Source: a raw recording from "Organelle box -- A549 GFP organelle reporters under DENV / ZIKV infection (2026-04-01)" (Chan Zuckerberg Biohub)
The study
Live human A549 lung adenocarcinoma cells, each well carrying one GFP-tagged organelle marker (SEC61B, TOMM20, EEA1 or CLTA), were imaged in 3D every 6 h on a spinning-disk confocal, with uninfected, Dengue-virus and Zika-virus wells (two replicate wells each).

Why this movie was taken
It is one of 17 Zika fields with the CLTA marker, from well D5; fields of one well may overlap and are not independent. Left panel: GFP-CLTA, a marker for clathrin-coated vesicles, as a maximum projection that may not span the cells' whole depth, shown reduced in size with gamma 0.7 and fixed contrast; the brightest parts can saturate. Right panel: label-free phase of the same field, one plane, reconstructed from brightfield. Scale 0.352 µm per pixel. There are only 4 frames, at 0, 6, 12 and 18 h after the first; filming began a few hours after virus was added, exact delay and dose not given. No channel reports which cells are infected. Cells can move, divide or detach unseen between frames. Bleaching, drift and focus are uncorrected. Nobody chose this field for what it shows.

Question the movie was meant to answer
In a Zika-exposed well, does the clathrin marker's distribution or brightness, or the cells' shape and number, change over 18 h, and does this differ from uninfected or Dengue wells?

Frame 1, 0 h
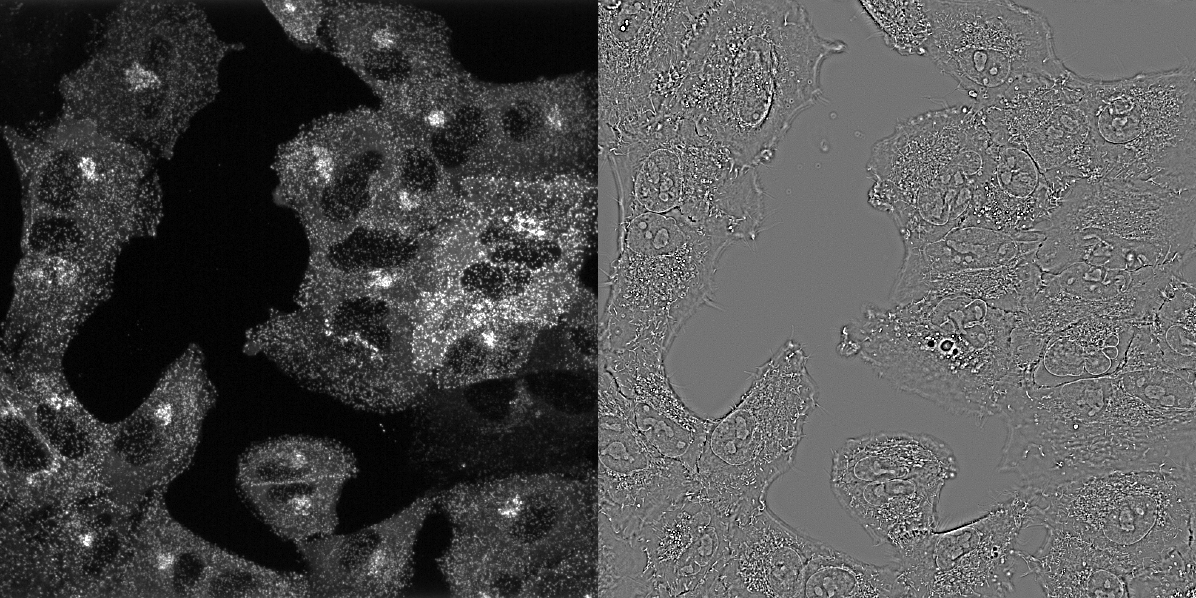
These A549 lung carcinoma cells are running ordinary clathrin traffic, with no evident sign of injury a few hours after Zika was added. Clathrin triskelia, each carrying light chains such as the tagged CLTA, assemble from a cytosolic pool into coats that bud vesicles from the plasma membrane, trans-Golgi network (TGN) and endosomes, then disassemble for reuse. All three pools seem present: fine puncta across each cell, probably mostly coated pits and vesicles; a dense cluster beside most nuclei, probably TGN and nearby endosomes; and a diffuse cytosolic haze. Nuclei exclude the haze, and the dots over them probably lie on the cell surface above or below. In one cell the cluster stretches into a ribbon along the nucleus, as Golgi membranes often do.

GFP-CLTA levels differ sharply between neighbours, which more likely reflects expression than infection. The cells are spread and adherent, forming islands around open substrate, with intact nuclei and nucleoli in phase. Two small cells meeting at a straight, CLTA-bright boundary may be recent daughters. One cell contains a few round vacuoles, which alone do not indicate infection.

In other work, Zika enters by clathrin-mediated endocytosis, replicates on ER membranes and exits through the Golgi. Much of the entry may precede this frame, so the movie mainly tests whether later infection alters clathrin traffic or cell survival.

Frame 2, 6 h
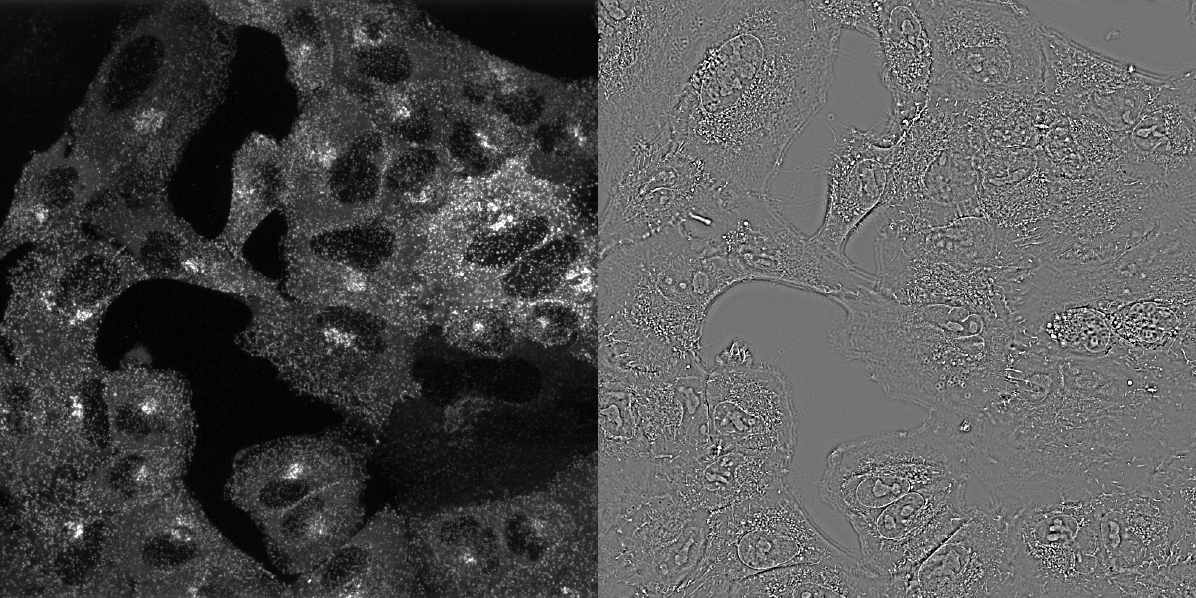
The cells are still migrating and spreading, and their clathrin system looks intact. Cells from the facing islands have extended into the open substrate and now meet across it, splitting the gap; bare substrate falls from about 18% to 8% of the field. That takes working actin and adhesion, and membrane recycling, to which clathrin contributes. Movement is not all outward: the pointed cell at the lower gap has shortened, leaving a knobbly, puncta-poor tip that is probably blebbing or retracting.

Puncta and juxtanuclear CLTA clusters persist in most cells. The ribbon-like cluster has become compact in what is probably the same cell, which keeps its distinctive lobed nucleus. Its large vacuoles are gone, although small round bodies remain nearby. Golgi rearrangement could explain the first change, but neither is a viral signature. Strongly and weakly expressing cells remain neighbours, supporting stable expression differences.

The proposed daughters remain paired but have spread. Another compact, granular pair beside the bright cells may be recent daughters, since one compact cell with a lobed nucleus occupied that place before, though stress is possible. No widespread cell loss is evident.

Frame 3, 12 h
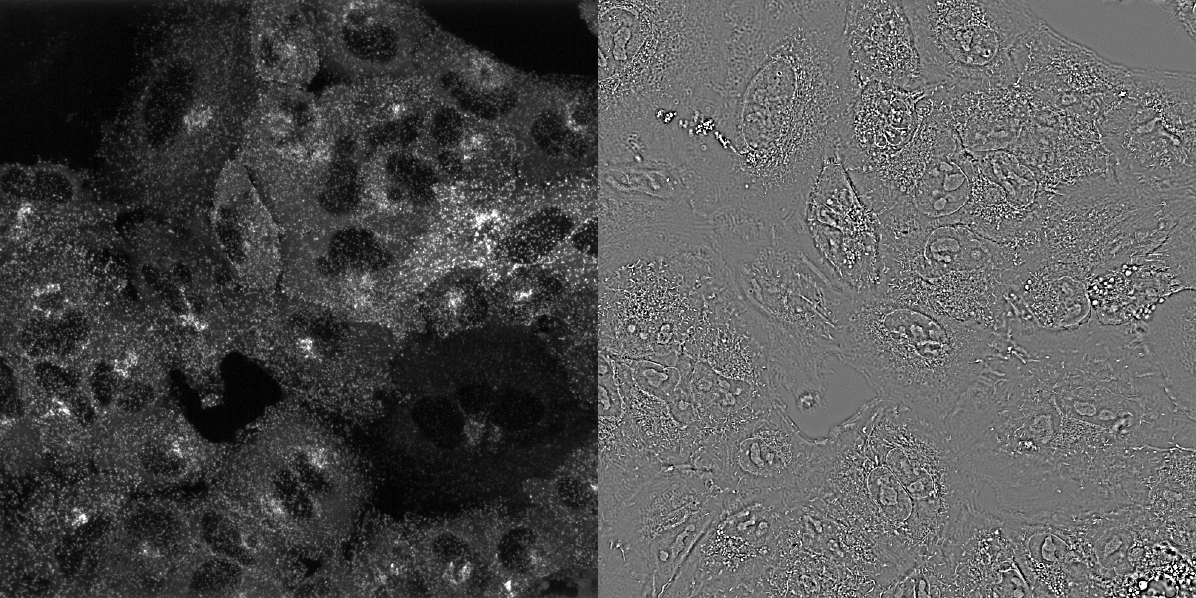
The sheet has nearly sealed itself: cells have spread and moved over the upper gaps, and only a small remnant of the lower one is left, plus open substrate at one field corner. That needs working adhesion, actin and membrane supply, so any infection present has not stopped cell movement across the group; uninfected and Dengue fields close their gaps in the same way.

Clathrin traffic also persists. Puncta and juxtanuclear CLTA clusters remain in most cells. The brightest cell's cluster is as intense as before, though the bright area around it has dimmed modestly. The field's brightest CLTA signal also declines in uninfected wells, so bleaching, focus or thinner spreading is likelier than lost coats.

One cell is probably already dying: at the field's lower corner, partly cut off by the edge, a body full of coarse refractile blebs carries smooth CLTA haze without puncta. The cell that bordered the two upper gaps is probably the one now narrow and spindle-shaped, with dark slits along its edges, or the compact granular cell next to it. It may be retracting or being squeezed by neighbours. Of the compact granular pair, one has probably flattened while the other now holds many round vacuoles or droplets. Zika causes ER-derived vacuolation in other work (reviewed in PMC6971992), but stress or lipid storage could also do this.

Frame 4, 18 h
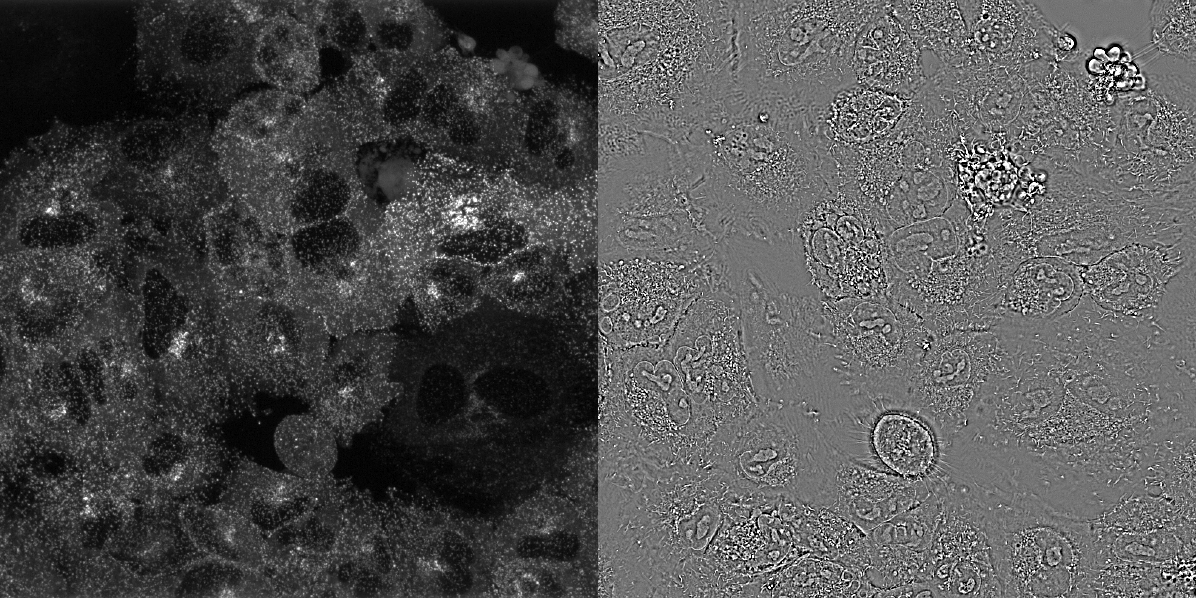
Cell death is now plain among cells that are otherwise coping. Beside the brightest cell, one cell has collapsed into a granular, blebbed body whose CLTA signal is smooth haze without puncta, so coats have probably disassembled or degraded as the cell died; autofluorescence could add to the haze. Six hours ago a spread cell with a clear nucleus, puncta and a juxtanuclear cluster lay there, so if it is the same cell it went from outwardly intact to collapsed within one interval. A second cluster of blebs near the upper edge looks like apoptotic remains, which may have drifted in.

A third cell has rounded up at the lower gap, ringed by retraction fibres. Its smooth outline, retained puncta and lack of a clear nuclear void or juxtanuclear cluster suit mitosis, when the nuclear envelope and Golgi disperse, although early detachment is possible. An uninfected field contains a very similar rounded cell.

The spindle-shaped cell has probably widened again. The vacuolated cell of the pair has either cleared its vacuoles or been replaced by a neighbour. Most survivors keep puncta and clusters, so no field-wide clathrin change is evident. The deaths cannot be assigned to Zika: a Dengue field has a similar collapsed body, small blebbed bodies occur without virus, and in other work wild-type A549 cells given a low Zika dose showed no clear killing even after six days (PMC7349056).

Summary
Clathrin triskelia, carrying light chains such as tagged CLTA, assemble into coats that bud vesicles from the plasma membrane, TGN and endosomes, then return to the cytosol. At 0 h these A549 cells show surface puncta, juxtanuclear clusters and cytosolic haze, with sharp differences in CLTA level between neighbours. By 6 h cells had extended across the open substrate and met, and by 12 h only a remnant of the lower gap was left, so adhesion, actin and membrane supply were working. Puncta persisted in most cells throughout. Clusters changed shape and brightness from cell to cell, as Golgi and endosomes normally do. At 12 h one cell of a compact pair held many vacuoles or droplets, and a cell cut by the field corner was probably already dying, with blebs and puncta-free CLTA haze. By 18 h one cell beside the brightest cell had collapsed, its CLTA now a smooth haze, and probable apoptotic remains lay near the upper edge. A third, rounded cell at the gap was probably in mitosis. Most cells remained spread and intact.

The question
This movie answers partly. Cell shape and coverage changed clearly: bare substrate fell from about 18% of the field at 0 h to 8% at 6 h and 2% at 12 h, and probable dying or dead bodies appeared from 12 h. Net cell number is uncertain because cells cross the field edges. Most cells kept clathrin puncta and clusters in all four frames. The brightest cell's cluster kept its peak intensity, while the bright area around it shrank and dimmed steadily to 18 h, partly as bright cells shifted toward the field edge.

Five other fields, viewed for comparison, suggest little here is specific to Zika. Gaps also closed in uninfected fields (39% to 16% and 27% to 3% bare over 18 h), a Dengue field (24% to 6%) and two more Zika fields. The brightest 1% of CLTA signal fell about 20% in two uninfected fields, 26% in Dengue and 21–26% in the other Zika fields, against 34% here, so most of the decline is probably bleaching, focus or spreading. Coarse, granular, high-contrast texture in phase increased by 18 h in all three Zika fields and the Dengue field and stayed low in the two uninfected ones. That could be an early infection effect, but the fields differ in crowding at the start, and one or two fields per well cannot settle it. Collapsed cells with puncta-free haze were seen here and in the Dengue field, and only small blebbed bodies in uninfected ones. Infected cells are not identified.

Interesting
1. One weakly expressing cell is probably binucleate. It appears to hold two nuclei with a CLTA cluster between them in all four frames. Failed cytokinesis, fusion or two overlapping sisters could explain it. The proposed daughters are a weaker case: their boundary is unclear at 12 h, but a line again separates what are probably the same two nuclei at 18 h. Confidence is moderate for the first and low for the second; a membrane stain and imaging every few minutes would test both.

2. The upper-left corner looks nearly empty in CLTA, yet phase shows a cell there in every frame, and it carries faint puncta. The tagged line therefore probably includes cells that express the tag very weakly, though a limited projection depth could contribute. Confidence is moderate; staining endogenous clathrin or sorting by GFP would test it, and CLTA-based estimates of coverage would be biased.

3. Vacuoles or droplets come and go: one cell has large ones at 0 h and only small round bodies at 6 h, and a cell of the granular pair is full of them at 12 h but not evidently at 18 h. Reversible endosomal swelling, lipid storage or viral vacuolation are possible. Confidence in reversal is moderate for the first cell, whose lobed nucleus identifies it, and low for the second, since a neighbour may have replaced it; lipid, LAMP1 and viral-antigen staining with faster imaging would separate these.

